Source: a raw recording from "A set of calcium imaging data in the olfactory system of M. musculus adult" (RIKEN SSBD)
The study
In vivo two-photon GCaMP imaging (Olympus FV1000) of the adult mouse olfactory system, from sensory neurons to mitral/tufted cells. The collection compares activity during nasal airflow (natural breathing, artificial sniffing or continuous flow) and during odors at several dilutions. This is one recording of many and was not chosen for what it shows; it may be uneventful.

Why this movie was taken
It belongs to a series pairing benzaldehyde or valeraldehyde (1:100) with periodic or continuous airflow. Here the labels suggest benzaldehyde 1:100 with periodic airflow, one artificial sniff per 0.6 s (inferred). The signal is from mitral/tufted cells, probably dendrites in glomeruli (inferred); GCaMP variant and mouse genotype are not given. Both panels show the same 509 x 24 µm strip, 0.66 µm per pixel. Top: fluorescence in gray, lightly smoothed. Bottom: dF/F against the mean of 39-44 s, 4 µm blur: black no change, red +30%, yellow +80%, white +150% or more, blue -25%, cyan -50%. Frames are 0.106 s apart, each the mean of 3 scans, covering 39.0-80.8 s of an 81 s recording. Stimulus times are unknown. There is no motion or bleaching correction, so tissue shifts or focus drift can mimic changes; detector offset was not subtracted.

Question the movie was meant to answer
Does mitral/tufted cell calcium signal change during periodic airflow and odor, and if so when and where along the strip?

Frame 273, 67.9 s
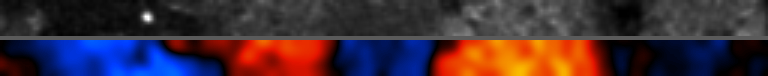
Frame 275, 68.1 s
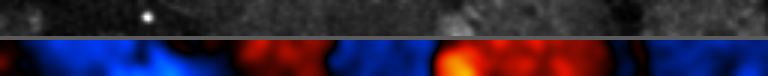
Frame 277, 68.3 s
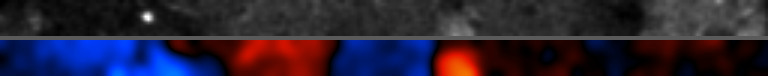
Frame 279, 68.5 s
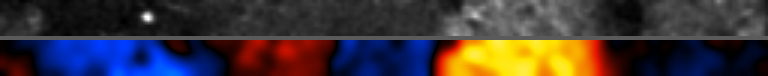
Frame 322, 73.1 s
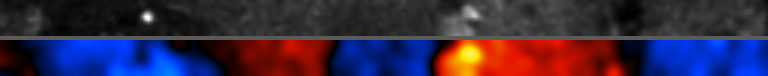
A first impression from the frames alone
A weakly responding glomerulus fires its largest, growing volleys 6-12 s after the probable odor offset. Frames: tufts flicker up at 66.7 s, reach about +15%, then +50%, then +75-90%, and plateau near +130-140% on each 0.6 s cycle until 72.7 s, falling close to reference between the early volleys. At odor onset this stretch gained only about +23%, yet it was among the first to rise (nearly +10% at 54.7 s) and was quickly cut short. Notes on other recordings: the benzaldehyde/periodic repeat shows the same timing; continuous airflow and valeraldehyde do not. Inference: early start, abortion, silence and graded return fit a high-affinity input in which strong odor pushes sensory axons into depolarization block or deep adaptation, so output returns as odor washes out. Rebound from interglomerular inhibition or late-arriving odor are alternatives. A pulse-gated after-response larger than the odor response is unusual.

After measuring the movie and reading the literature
Smell-sensing spot fires hardest after odor ends
In both recordings of an almond-like odor given with puffed air, all from one mouse, a spot in the smell center of the brain flickers briefly, falls silent, and 6 to 12 seconds after the odor has probably ended fires growing bursts nearly half a sniff cycle away from its normal rhythm.

The cause was not tested: no recording shows sensory axons, odor concentration or a second dose. The observation itself holds in 2 of 2 benzaldehyde/periodic recordings, for one of five domains measured, in one field of one animal.

In the stretch before the dark gap, mitral/tufted signal rises in the first frame of the benzaldehyde response, collapses within about 0.6 s and sits below baseline from about 61 to 66 s. From 66.7 s it returns on every 0.6 s air pulse, growing to about six times the onset transient. The repeat matches the delay within about 0.1 s.

The late volleys are not the ordinary air response enlarged. Against a stable reference domain, 20 of 20 late cycles in the two recordings are shifted, by about 170 degrees; 0 of 20 valeraldehyde cycles are. The shift is already present in the first small cycles during benzaldehyde. Phase alone cannot say whether this is a lag or a lead.

Raw-data handling is an unlikely cause. Each frame averages three scans, giving under six samples per cycle, which blunts peaks; the reference domain is averaged identically and keeps its phase. Drift is small and G never saturates. The excerpt omits the first 39 s, and stimulus times are inferred: odor about 54.7-60.6 s, airflow ending near 72.7 s.

Continuous airflow gives no volleys but a small hump, a ramp from 71.9 s and a burst as flow appears to stop (one recording).

My preferred reading, 38%, is a sensitive input overdriven into block or adaptation, recovering as residual odor clears. Several measurements speak against it. The most strongly silenced domain, A, never returns in the periodic movies and does not flash when puffs stop. A and C lose their air rhythm as well, as broad inhibition would produce. Airflow stop alone raises this domain in 3 of 3 valeraldehyde movies. The onset and late maps overlap but differ at both edges, so the same tufts may not carry both. Circuit release (30%) is therefore close behind, then late-arriving odor (20%) and a second valve event (8%).

The probable source paper could not be read; its Figure 8/S8 may display these traces. The nearest paper opened, PMC11908152, reports that sensitive mouse glomeruli often respond less at high concentration and attributes this to inhibition. Offset responses are known in mouse bulb cells and locust receptor neurons. What remains new is the delayed, growing, airflow-gated and phase-shifted return. The decisive test is to image sensory axons with a measured odor trace at several doses: block predicts an earlier return at lower dose.

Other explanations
1. Circuit release (about 30%). Benzaldehyde-recruited inhibition wanes and G rebounds. For: G is below baseline before returning; A, C and G all lose their air rhythm; airflow stop alone lifts G to 0.41-0.48 in 3 of 3 valeraldehyde movies. Against: valeraldehyde drives B harder (mean 4.9-5.2 against 1.4-2.0) with no late volleys in G, 0 of 3; but which glomeruli inhibit G is unknown. The phase shift does not separate this from the best explanation.

2. Late-arriving or released odor or metabolite (about 20%). For: needs puffs, grows smoothly, phase-shifted. Against: G also responds in the first frame, although the late source may not be exactly the same tufts.

3. Second valve event or leak near 66 s (about 8%). For: midway between probable odor-off and puff-off, and the continuous recording has a hump at 65-66 s. Against: graded start over several cycles; A, C and B change little; reference rhythm does not step. Only a valve log can exclude it.

4. Motion, focus, bleaching, scaling, averaging (<2%). Confined to one domain, no saturation, repeated; the reference domain, averaged identically, keeps its phase.

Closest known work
Nearest opened: PMC11908152 (passages read). Mouse mitral/tufted glomeruli often respond less at higher concentration, mostly the sensitive ones; the authors explain it by inhibition, which favours rival 1. Same: weak output at strong odor. Left as new: the late, growing, airflow-gated, phase-shifted return.
- PMC9925048 (passages read). Locust receptor neurons have offset responses that grow over repeated odor pulses. Differs: insect, immediate at odor removal, growth across odor pulses.
- PMC3578271 (passages read). Mouse juxtaglomerular OFF cells respond at odor end. Differs: transient, not output-cell tufts, no 6 s delay described.
- PMC6397952 (passages read). Some mitral/tufted cells respond to concentration decreases. Differs: single-sniff scale.
- PMC9352350 (passages read). Benzaldehyde listed with a highly sensitive glomerulus (8E-11 M). Differs: low concentration, input only.
- PMC7378796 (passages read). Sniff-locking and calcium lag; no such after-response in the passages.
- PMC7335155 (passages read). Antagonism in sensory neurons; no match to this timing.
- PMC5719977 (opened). No hit for 'offset' or 'rebound'.

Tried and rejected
- Hidden airflow change at 66 s: the right domain keeps steady amplitude and phase.
- Indicator lag making large events look late: A's valeraldehyde responses (about 1.1) come earlier than its baseline, not later.
- Spill from the bright 440-465 px body: all slices to 590 px return at equal strength and phase.
- Late return as a general feature: absent in A, C and the right domain. B's rhythm after valeraldehyde grows from 64 s (0.07 to about 0.24), but at its baseline phase.
- 'Continuous airflow does not': too strong.
- Flow pause as a general release of silenced glomeruli: not supported; A flashes in the continuous movie but in 0 of 2 periodic ones.
- Flow-off as sole cause of the continuous-flow response: the ramp precedes it; the later plateau may be partly the flow-off rise also seen with valeraldehyde.
- One search was refused, allowance spent; PMC3761593 was not in the open collection.

